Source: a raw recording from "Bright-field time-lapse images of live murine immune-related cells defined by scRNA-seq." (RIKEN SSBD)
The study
The depositors filmed single live mouse cells in bright field, then isolated each with an automated cell picker and gave it a type by single-cell RNA sequencing. One set covers three cell lines (T cell, leukemia, hematopoietic progenitor); another covers primary blood CD4+ T, CD8+ T and B cells.

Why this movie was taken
It is one of many recordings in a collection pairing live-cell images with sequencing-defined types, and was not chosen for any event. It shows one cell typed as the leukemia line; the file name suggests the three lines were imaged as a mixture. Greyscale transmitted light, 20x objective, inverted Nikon Ti2-E, one focal plane. There is no reporter: brightness is optical contrast and depends on focus. 30 frames, 1 min apart, 0 to 29 min. The field is a 32 x 32 µm crop, enlarged 4x from 100 x 100 px (0.08 µm per pixel as shown), so fine detail is limited. The crop appears to be re-centred on the cell in each frame, so travel cannot be read. No treatment or control is recorded; medium, temperature and substrate are unknown.

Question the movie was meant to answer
What do the outline, size and internal texture of a cell of this type look like in bright field, and do they change over 29 min?

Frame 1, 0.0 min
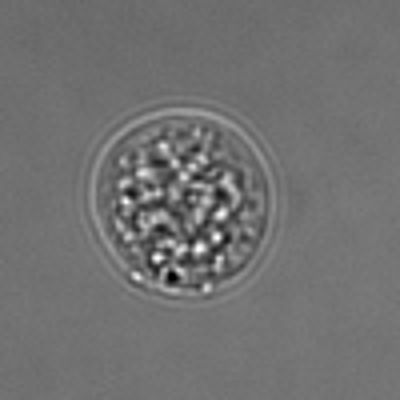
The subject is a single mouse leukemia-line cell, assigned that type by sequencing after filming. Blood-lineage cells like this usually grow in suspension. In a living cell, cortical actin and myosin beneath the plasma membrane, together with osmotic balance, keep the shape close to spherical, and a large nucleus typically takes up much of the volume. Mitochondria, vesicles and lipid droplets crowd the remaining cytoplasm, moved by motors and by random jostling. The movie asks how stable this outline and internal texture are over 29 min without any recorded stimulus.

The cell is now rounded and unpolarized, about 14.5 µm across, with a smooth, continuous edge and no lamellipodium, uropod or bleb, so it is probably loosely attached or unattached. Its interior is densely granular, while a smoother peripheral zone, broader on one side, suggests organelle-poor cortex or cytoplasm. One very dark body lies near the margin with small bright spots at the edge beside it; these could be a lipid droplet, a vacuole or attached particles, and focus alone can turn such bodies bright or dark.

The rim is unusually faint, roughly a fifth to a third as strong as in three other leukemia-line cells from this collection. A cell bends light less when it loses cytoplasmic solute and protein, as permeabilized cells do (PMC6716545), so a leaky membrane is possible, although focal height also sets rim strength. The smooth outline argues only against gross rupture. No nuclear boundary or chromosome plate can be identified, and organelle motion and later shape should help judge viability.

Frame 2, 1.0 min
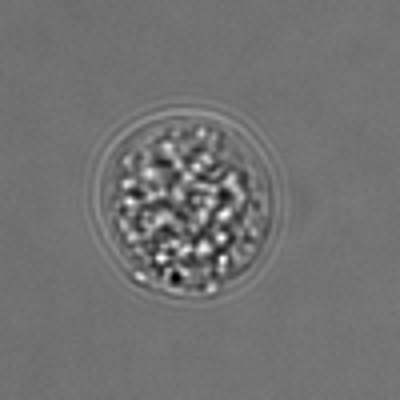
The cell holds its interior almost still over this minute. Nearly every granule can be matched to its earlier position, including the dark body and both bright spots at the margin. The whole pattern shifts with the outline by about one camera pixel, as re-centring would produce. The edge dims by about a third, with slight changes in granule contrast, so the cell probably sits at a slightly different focal height. It has not rolled noticeably, and the marginal spots are probably attached to it or inside it, since free particles would have drifted away.

Vesicles carried by motors can travel a micrometre or more within seconds in many cells, but no such run is evident here. Three other leukemia-line cells filmed at the same interval change shape and reshuffle their granules almost completely within a minute, so this stillness is unusual for the line. Crowding alone would probably not produce it. In other work, intracellular motion almost disappears in chemically fixed cells and is lost in cells killed by ultraviolet light (PMC6458150), and blocking myosin reduces organelle dynamics in a leukemic T-cell line (PMC8508806). Low ATP, a dying or dead cytoplasm, or cool medium acting on this cell are therefore the leading candidates, though one minute is short. The round outline and diameter are unchanged, giving no sign of swelling, blebbing or spreading.

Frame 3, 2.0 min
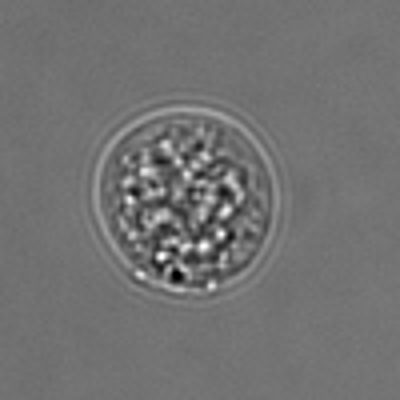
The cell keeps its organelles in nearly the same arrangement for a second minute, so the crowded cytoplasm still behaves more like a caged packing than a stirred fluid. The larger granules, the dark marginal body and both spots at the edge hold their positions relative to one another, which again argues against rolling and against any large-scale streaming.

Several granules change contrast without travelling: one near the margin opposite the dark body fades, another on the dark body's side dims, and the dark body itself looks slightly larger. Some of these organelles may have moved a fraction of a micrometre up or down, but the whole cell edge also brightened and thickened, so a small focus shift probably explains much of it. The cell's diameter and round outline are unchanged, so there is still no sign of swelling, blebbing or polarization. Persistent caging extends the arrest seen in the first minute; it fits an energy-starved or dead cytoplasm more readily than an active one, but does not prove either.

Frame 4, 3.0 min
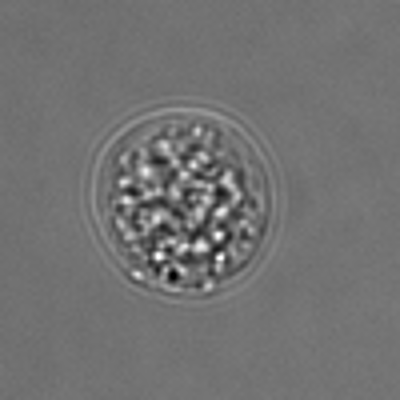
The cell keeps its caged organelle arrangement through a third minute, and the contrast changes of the last interval now partly reverse. The granule that faded near the margin opposite the dark body is bright again, as is the one that dimmed on the dark body's side, while the cell edge has thinned and dimmed. Such a joint reversal points to a small change in focal height, so the earlier fading is poor evidence that those organelles moved.

Small granules in the smoother zone on the broader side also stand out more. That zone therefore holds some organelles, probably lying slightly above or below the previous focal plane, and is not simply empty cortex. The dark body and both marginal spots keep their places, though one spot is dimmer. With no clear change in diameter or roundness, the cell shows neither swelling nor polarization, and any local organelle jostling remains too small to separate from focus.

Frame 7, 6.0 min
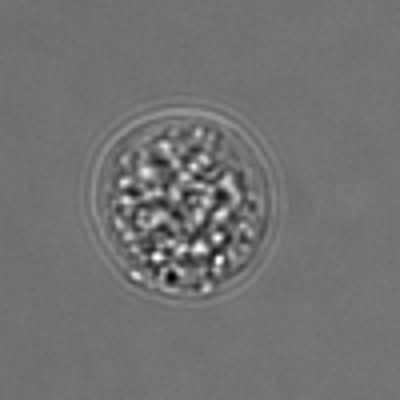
The cell still holds its organelles as one caged assembly, with nearly every granule keeping its neighbours over three more minutes. The assembly does turn slightly as a unit. It holds still to 4 min, turns counterclockwise by about one degree by 5 min, and then reverses, turning clockwise by a little over two degrees by 6 min. The net turn since 3 min is therefore only about one degree clockwise. Each displacement is under one camera pixel, but neither focus nor re-centring would make opposite margins move in opposite senses.

The dark body turns too, and so do the two bright spots, which sit right at the cell's edge. The slight irregularities of the outline follow as well, so the whole cell probably rocked, moved by the medium on a loose contact. Rotation of the contents beneath a stationary cortex is less likely.

One local change stands out: a small ring-like group of granules, away from the smoother zone, sharpens by 4 min and stays distinct, perhaps through a slight change in height or spacing. The diameter and outline remain stable, with no swelling, blebbing or polarization. The contents move only with the cell, which deepens the impression of an arrested cytoplasm.

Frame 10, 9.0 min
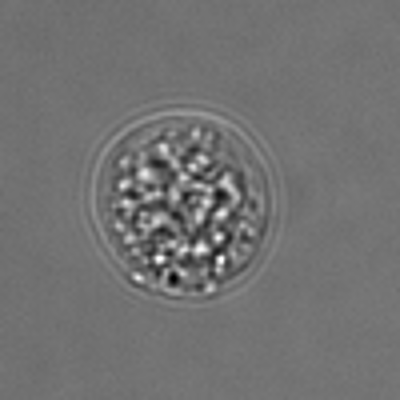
The cell's granule assembly makes its widest swing so far, still moving as one body. It turns clockwise by a further degree or so to 7 min, then reverses and turns counterclockwise by about three degrees over the next two minutes, ending about two degrees back from its 6 min position. Granules at opposite margins shift in opposite senses, and the dark body and both spots at the cell's edge turn through the same angle. The displacements are only about a camera pixel, but their agreement at the centre, near the margin and at the edge makes rotation more credible than it was at 6 min.

A reversal fits passive rocking of a loosely held sphere in moving medium better than steady, one-way spinning. Because the edge turns with the interior, a turn of the contents alone beneath the cortex is unlikely. Neighbouring granules keep their spacing, so the cytoplasm resists internal shear and turns like a gel. The ring-like group softens slightly at 9 min, so its earlier sharpening probably reflected tilt or focus rather than regrouping. The diameter and smooth outline hold, with no bleb or protrusion.

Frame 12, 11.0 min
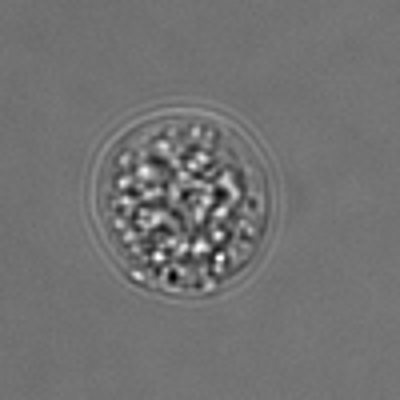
The cell's granule assembly stops turning over these two minutes and stays locked together. From 9 to 11 min, granules at opposite margins, the dark body and both marginal spots shift with the cell outline by less than about one camera pixel, as re-centring would produce. Any leftover rotation is well under a degree. A turn one way, a return and then a pause suits a loosely held cell nudged now and then by the medium better than a steady internal motor.

A small local change does appear in the otherwise frozen interior. Near the cell's centre a dark granule deepens by 10 min and remains dark at 11 min. The edge changes only slightly, so this organelle may have settled or shifted by a fraction of a micrometre, although a subtle focus change is possible. Within the smoother zone, a small dark granule near the margin is also more distinct at 11 min. It keeps its place, so a slight change in its height or in focus is likelier than new material. Neighbouring granules keep their spacing and the round outline holds, so the cell still shows no directed organelle transport at this sampling, and no swelling, blebbing or polarization.

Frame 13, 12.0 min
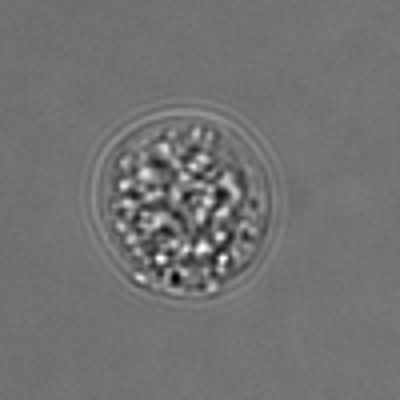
The cell's granule assembly resumes turning after its two-minute pause, again as one body and in the counterclockwise sense of the 7 to 9 min return. Granules at opposite margins shift by different amounts, those on the dark body's side moving sideways more than those across from it. After allowing for the small shift shared with the outline, this is a turn of roughly one degree. The dark body and both spots at the cell's edge take part by a similar angle, although displacements are still about half a camera pixel, so the size is tentative.

Resuming in the same direction makes a simple to-and-fro rock less compelling. Intermittent small nudges on a loosely held sphere remain the likeliest cause, and because the edge spots turn too, the whole cell is probably moving rather than its contents alone. Neighbouring granules keep their spacing, so the cytoplasm continues to act like a gel. The ring-like group and the small dark granule in the smoother zone persist, and the outline shows no swelling, bleb or protrusion.

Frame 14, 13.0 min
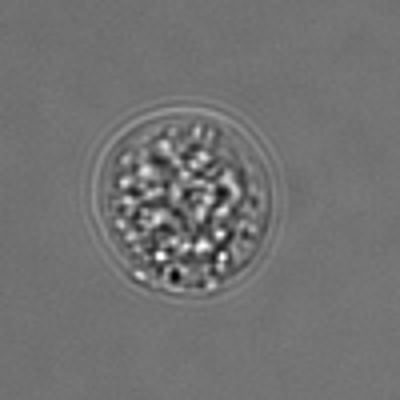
The cell's granule assembly appears to turn back slightly, now clockwise, over this minute, while neighbouring granules keep their spacing. The outline and contents first share a shift of less than one camera pixel, as re-centring would give. Once that is removed, granules on the dark body's side move sideways one way and those across from it the other, a turn of under one degree. It is close to the measurement limit.

If real, the turn undoes much of the previous one, so I would soften the 12 min note: to-and-fro rocking is plausible again. Small nudges in alternating directions on a loosely held sphere would do this, and so would random rotational jostling. A steady internal motor fits less well.

The small dark granule in the smoother zone blurs a little and the dark body looks slightly broader, but neither travels, so height or focus probably explains both. The cell still shows no directed transport, bleb or swelling.

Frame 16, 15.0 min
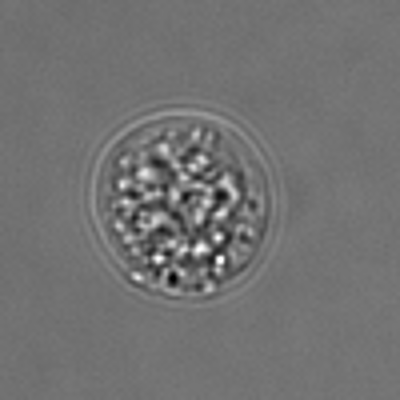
The cell's granule assembly rocks as one body, turning clockwise by somewhat under two degrees by 14 min and about one degree back by 15 min. After the movement shared with the outline is removed, the swing at the margin is only about half a camera pixel, but granules on all sides agree on its direction and the spots at the cell's edge follow it.

The small, reversing turns suggest restraint. By a rough estimate, Brownian motion alone would turn a free sphere this size in watery medium by more than ten degrees in a minute. The cell probably has weak adhesive contact with the substrate, so I would revise the earlier "unattached" option. Elastic adhesions would let it rock and recoil. Such contact need not be active, because a dead cell can also stick to the dish.

The small dark granule in the smoother zone sharpens again without travelling, consistent with height or focus. Neighbouring granules keep their spacing and the outline stays round, so there is still no sign of directed transport, swelling or blebbing.

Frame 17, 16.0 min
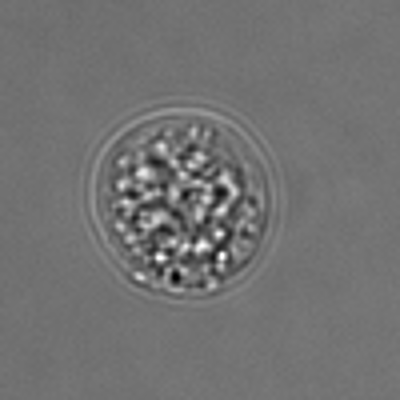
The cell's granule assembly makes a fast turn, about two degrees counterclockwise in one minute and still as one body, matching in size the clockwise turn between 5 and 6 min. Once the small shift shared with the outline is removed, the granules around the whole margin move consistently in that sense. The dark body and both spots at the cell's edge take part. Each displacement remains under one camera pixel.

Elastic recoil, which I favoured at 15 min, does not explain this alone, because the turn carries the assembly past its 13 min orientation, further counterclockwise than at any earlier time. Weak contacts that give or slip under a fresh nudge from the medium fit better, and Brownian torque could contribute. Cytoskeletal forces turning only the contents are unlikely, because the edge turns through the same angle.

Neighbouring granules keep their spacing, so even this faster turn produces no obvious internal shear in the gel-like cytoplasm. The small dark granule in the smoother zone blurs again, probably through tilt or focus. The round outline shows no swelling or bleb.

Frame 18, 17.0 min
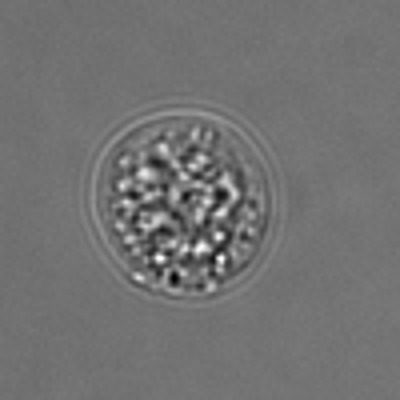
The cell's granule assembly swings back clockwise by a little over one degree, undoing more than half of the previous minute's turn. After the small shift shared with the outline is removed, granules at opposite margins move in opposite senses. The dark body and the bright spots at the edge beside it join the motion, although every displacement is still below one camera pixel.

This return weakens the slip I favoured at 16 min. Contacts that had simply given way would have no reason to pull the cell back, whereas stretchy adhesions would, and an incomplete return suits a viscoelastic tether. A chance nudge in the opposite direction would look the same. Repeated reversals with little net turning argue against a steady internal motor, and the edge follows the contents again, so twisting against a stationary cortex is also unlikely.

Neighbouring granules keep their spacing through both swings, so the cytoplasm remains gel-like without visible organelle transport. Slight softening of some granules fits tilt or focus. The round outline shows no swelling or bleb.

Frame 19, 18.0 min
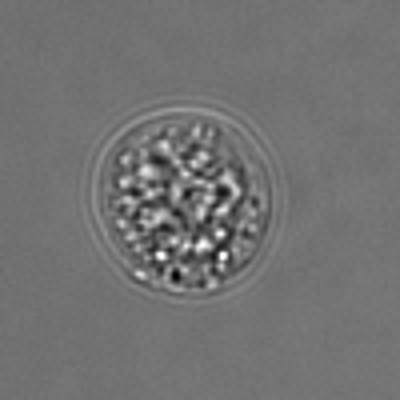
The cell's granule assembly stops turning this minute, so the two quick swings are followed by a pause like the one at 9 to 11 min. Granules on all sides, the dark body and the bright spots at the margin shift together with the outline by less than one camera pixel, as re-centring would produce, and any leftover rotation is too small to measure.

A weakly tethered cell that has settled after a nudge would rest like this. The assembly does not keep creeping back toward its 16 min or earlier orientation, so this minute adds no support for slow viscoelastic recoil, nor does it exclude intermittent nudges or cytoskeletal forces.

One granule between the dark body and the smoother zone becomes brighter and rounder without clearly leaving its neighbours, probably through a small change in height or focus. The contents otherwise stay caged, and the round, smooth outline still shows no swelling, bleb or polarization.

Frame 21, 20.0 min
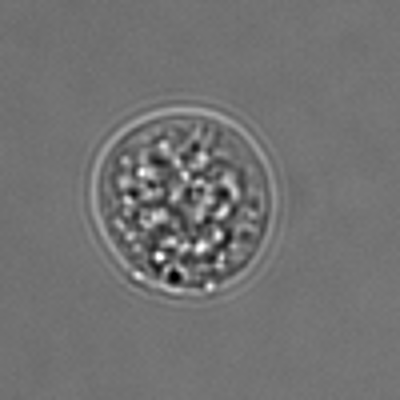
The cell keeps its contents caged. It stays still from 18 to 19 min, and then by 20 min it sits at a different height relative to the focal plane. Its whole edge brightens and thickens, the dark marginal body looks larger, and the small dark granule in the smoother zone blurs. The granule that had brightened on the dark body's side dims in place, which supports the height or focus reading I gave it. The cell showed much the same combination at 2 min, and it reversed a minute later, so this is probably an optical section through a slightly different level rather than granules being lost or swelling.

The stage may have drifted, or the cell may have bobbed on weak contacts. Granules near the dark body also shift sideways by about one camera pixel while those opposite barely move, which could be a slight clockwise turn, or tilt. Most larger granules keep their neighbours, and the outline remains round without a clear change in diameter, bleb or protrusion.

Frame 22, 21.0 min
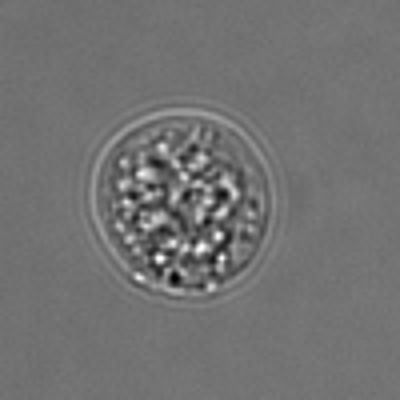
The cell returns about halfway toward its earlier level relative to the focal plane. The edge thins and dims, the dark marginal body looks smaller again, and small granules in the smoother zone sharpen where they were. This quick reversal, like that from 2 to 3 min, supports my reading of the 20 min change as a height or focus shift rather than organelle loss or swelling. It still cannot tell stage drift from a cell bobbing on weak contacts.

The granule assembly also turns counterclockwise by about one degree once the small shared shift is removed, with both marginal spots following. The rotational displacement is below half a camera pixel, so it is tentative. It opposes the possible clockwise turn at 20 min and suits continued small rocking with little net rotation. A vesicle-like granule near the smoother zone brightens while a bright one across the cell broadens, probably through tilt. Neighbours stay together and the round outline shows no bleb or protrusion.

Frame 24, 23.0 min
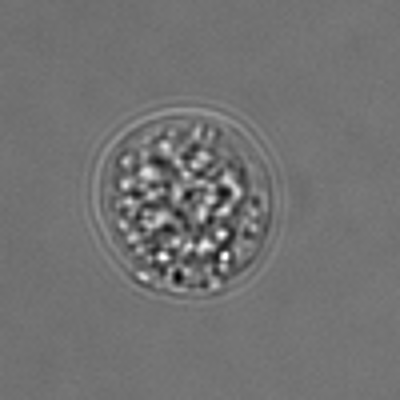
The cell keeps its contents caged while its level relative to the focal plane goes on changing in the direction begun at 21 min. By 22 min and further by 23 min the edge dims and thins, both marginal spots fade, and the dark granules in the smoother zone become sharper where they are. The vesicle-like granule near that zone keeps brightening step by step without leaving its neighbours. Because this tracks the edge dimming, I would now attribute it more to height or focus than to the tilt suggested at 21 min. A slow local rise or sinking of that vesicle is still possible.

The granule assembly barely moves to 22 min, then shifts with the outline by about one camera pixel, as re-centring would produce. Beneath that shared shift it turns counterclockwise by about one degree by 23 min, with the centre, the margin and the edge agreeing, so the small whole-cell rocking continues. The gel-like cytoplasm shows no directed transport, and the round outline gives no evidence of swelling, blebbing or polarization.

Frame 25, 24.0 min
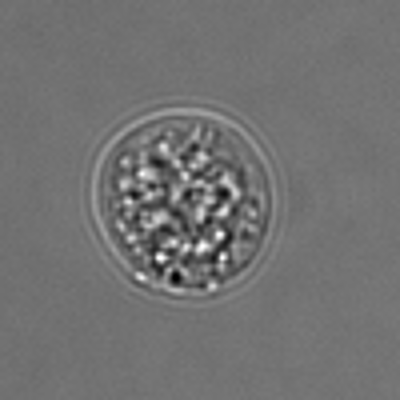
The cell reverses its drift relative to the focal plane while its contents stay caged. Its edge brightens and thickens, the dark marginal body looks broader, and the small dark granules in the smoother zone blur in place. The vesicle-like granule near that zone, which had brightened stepwise to 23 min, now dims slightly. Because it follows the edge again, the slow independent rise or sinking of that vesicle that I left open at 23 min becomes less likely. Stage drift and a cell bobbing on weak contacts remain equally possible.

The granule assembly and both marginal spots shift together by about half a camera pixel, as re-centring would produce. The slightly larger shift on the dark body's side would be a clockwise turn of about half a degree, too small to trust. Neighbours keep their spacing, and the round outline shows no swelling or bleb.

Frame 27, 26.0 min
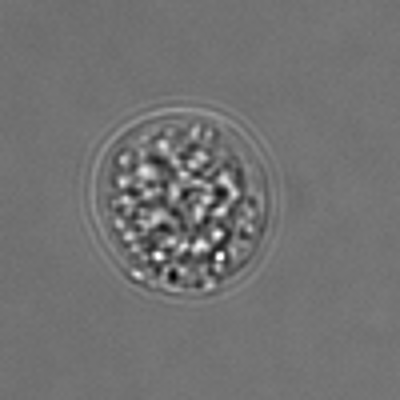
The cell reverses its focal level once more while its contents stay caged. Mostly by 25 min and holding to 26 min, its edge dims and thins, the dark marginal body narrows, both marginal spots fade, and small dark granules in the smoother zone sharpen in place. The vesicle-like granule near that zone brightens again, repeating its 21 to 23 min behaviour. Its contrast has now followed the edge in both directions, so it is probably a fixed vesicle or droplet seen at different levels, not one being transported or filling.

The bright granule across the cell broadens as it did at 21 min, so I would now attribute that earlier broadening to focus more than tilt. The assembly also turns clockwise by nearly one degree, split between the two minutes. Margins on all sides agree, but each step is near the measurement limit and adds only to the small rocking. Neighbours keep their spacing, and the round outline shows no swelling, bleb or polarization.

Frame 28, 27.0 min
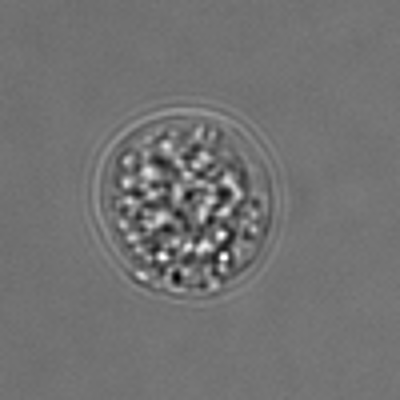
The cell rests this minute, with its contents still locked together and no measurable turning. Granules on all sides, the dark marginal body and the bright spots beside it shift with the outline by about one camera pixel, as re-centring would produce. Any leftover rotation is only a few tenths of a degree, too small to read. This pause resembles those at 9 to 11 and 17 to 18 min and suits a weakly tethered cell between nudges, though it does not identify what produces the turns.

The focal level also changes little, because the vesicle-like granule near the smoother zone stays bright and the edge remains thin. Near the cell's centre, a dark granule becomes darker and more compact without leaving its neighbours. It may have shifted slightly in height, but the change is no larger than earlier focus-related flicker. The round outline shows no swelling, bleb or polarization. Stillness this prolonged, in a line whose other filmed cells keep changing shape and contents, makes an arrested cytoplasm likelier than a merely quiet one.

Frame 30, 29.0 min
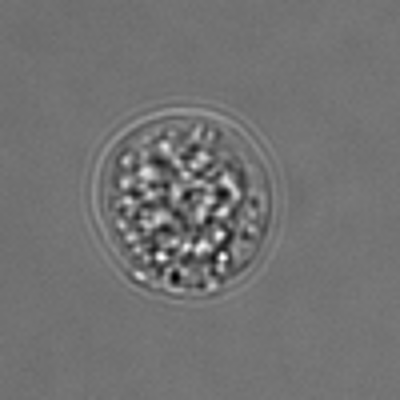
The cell ends the recording as it began, round and smooth-edged, with its contents still caged and no measurable turn in these two minutes. Granules on all sides, the dark marginal body and the bright spots beside it shift with the outline by less than about half a camera pixel, as re-centring would produce. The vesicle-like granule near the smoother zone dims slightly as the edge brightens, and the central granule that had darkened by 27 min loosens again, so that extra darkening was probably focus flicker.

Over 29 min the cell shows only small, reversing turns and no change in size or outline. Beneath the turns, the granule pattern changes slowly and cumulatively even between moments at the same focal level. Local positions differ from those at 1 min by only about 0.06 µm typically and under 0.2 µm at most, as slow settling, jostling or slight tilt would give.

A weakly held cell with an arrested, gel-like cytoplasm explains this best. With its faint rim and the lively behaviour of other cells of this line, it was probably dying or already dead, though no viability dye was used. Successful RNA typing argues against long decay, but does not prove life: damaged cells can enter sequencing libraries and even look intact (PMC4758103). A living cell stalled by cold or low ATP remains possible.

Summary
This leukemia-line cell stayed a nearly round, immobile body about 14.5 µm across for 29 min, with no measurable change in diameter. Its densely packed granules, probably vesicles, mitochondria and lipid droplets, moved as one gel-like assembly, and most kept the same neighbours throughout. The arrested interior and unusually faint rim make a dying or dead cell, or one stalled by low ATP or cold, likelier than a healthy resting one.

The cell made small reversing turns, up to about two degrees in a minute and three degrees in a swing, within a total range of about five degrees. It turned counterclockwise to 5 min, clockwise to 7, back by 9, paused to 11, rocked to 15, turned counterclockwise at 16 and partly back at 17. Later turns were about one degree or less, leaving about one degree of net counterclockwise turn. The spots on its edge turned with its contents, so the whole cell probably rocked on weak contacts, nudged by the medium or by Brownian torque.

Many granules changed contrast reversibly with the edge (0 to 3 and 20 to 26 min), indicating small changes in focal height. No directed transport, swelling, blebbing, polarization or division was seen.

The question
The movie answers well for this cell. It has a smooth, round outline, a stable diameter, and a densely granular interior with a smoother peripheral zone on one side; a very dark body and two bright spots persist at the margin. Outline and size do not change. Overall texture is retained, but the granule pattern alters slowly: local shifts typically reach only about 0.06 µm between 1 and 29 min. Faster flicker mainly follows focus, as at 20 and 21 min.

The cell should not be taken as typical of the line. Three other leukemia-line cells from the collection have much stronger rims, extend protrusions or change shape, and reshuffle their granules almost completely from one minute to the next. In other work, intracellular motion almost disappears after chemical fixation and is lost in cells killed by ultraviolet light (PMC6458150). A sequencing-based type does not settle viability, since damaged cells can enter libraries and even look intact (PMC4758103). One plane, coarse pixels and one-minute sampling still hide the nucleus, organelle identities and brief transport.

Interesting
1. The interior is arrested and the rim is faint. Loss of cytoplasmic mass through a leaky membrane would weaken the rim, as permeabilization lowers cell mass density (PMC6716545). I am fairly confident that this cell is not behaving like its fellows and moderately confident that it was dying or dead. Focal height contributes to rim strength, and temperature and ATP are unknown. A membrane-impermeant DNA dye with a mitochondrial potential dye would test this, and the share of mitochondrial transcripts in its sequencing record could be checked.

2. The organelles and edge turn together with little visible shear. I am fairly sure this is whole-cell rocking and unsure what drives it. Surface-bound beads filmed at seconds per frame, with and without medium flow, would help.

3. The granule pattern changes slowly and in one direction even when frames at equal edge brightness are compared. A central granule darkens by 10 to 11 min and stays darker than at the start, and small dark granules in the smoother zone are clearer at 21 min than at 0 min. Slow settling, thermal creep or slight tilt could do this. My confidence in the change is good and in its cause low; z-stacks with organelle dyes would separate these.

4. The dark marginal body and nearby bright spots stay with the cell throughout. They could be lipid droplets, vacuoles or attached debris. I am fairly sure they are associated with the cell and unsure what they are; lipid, lysosome and membrane dyes would distinguish these.

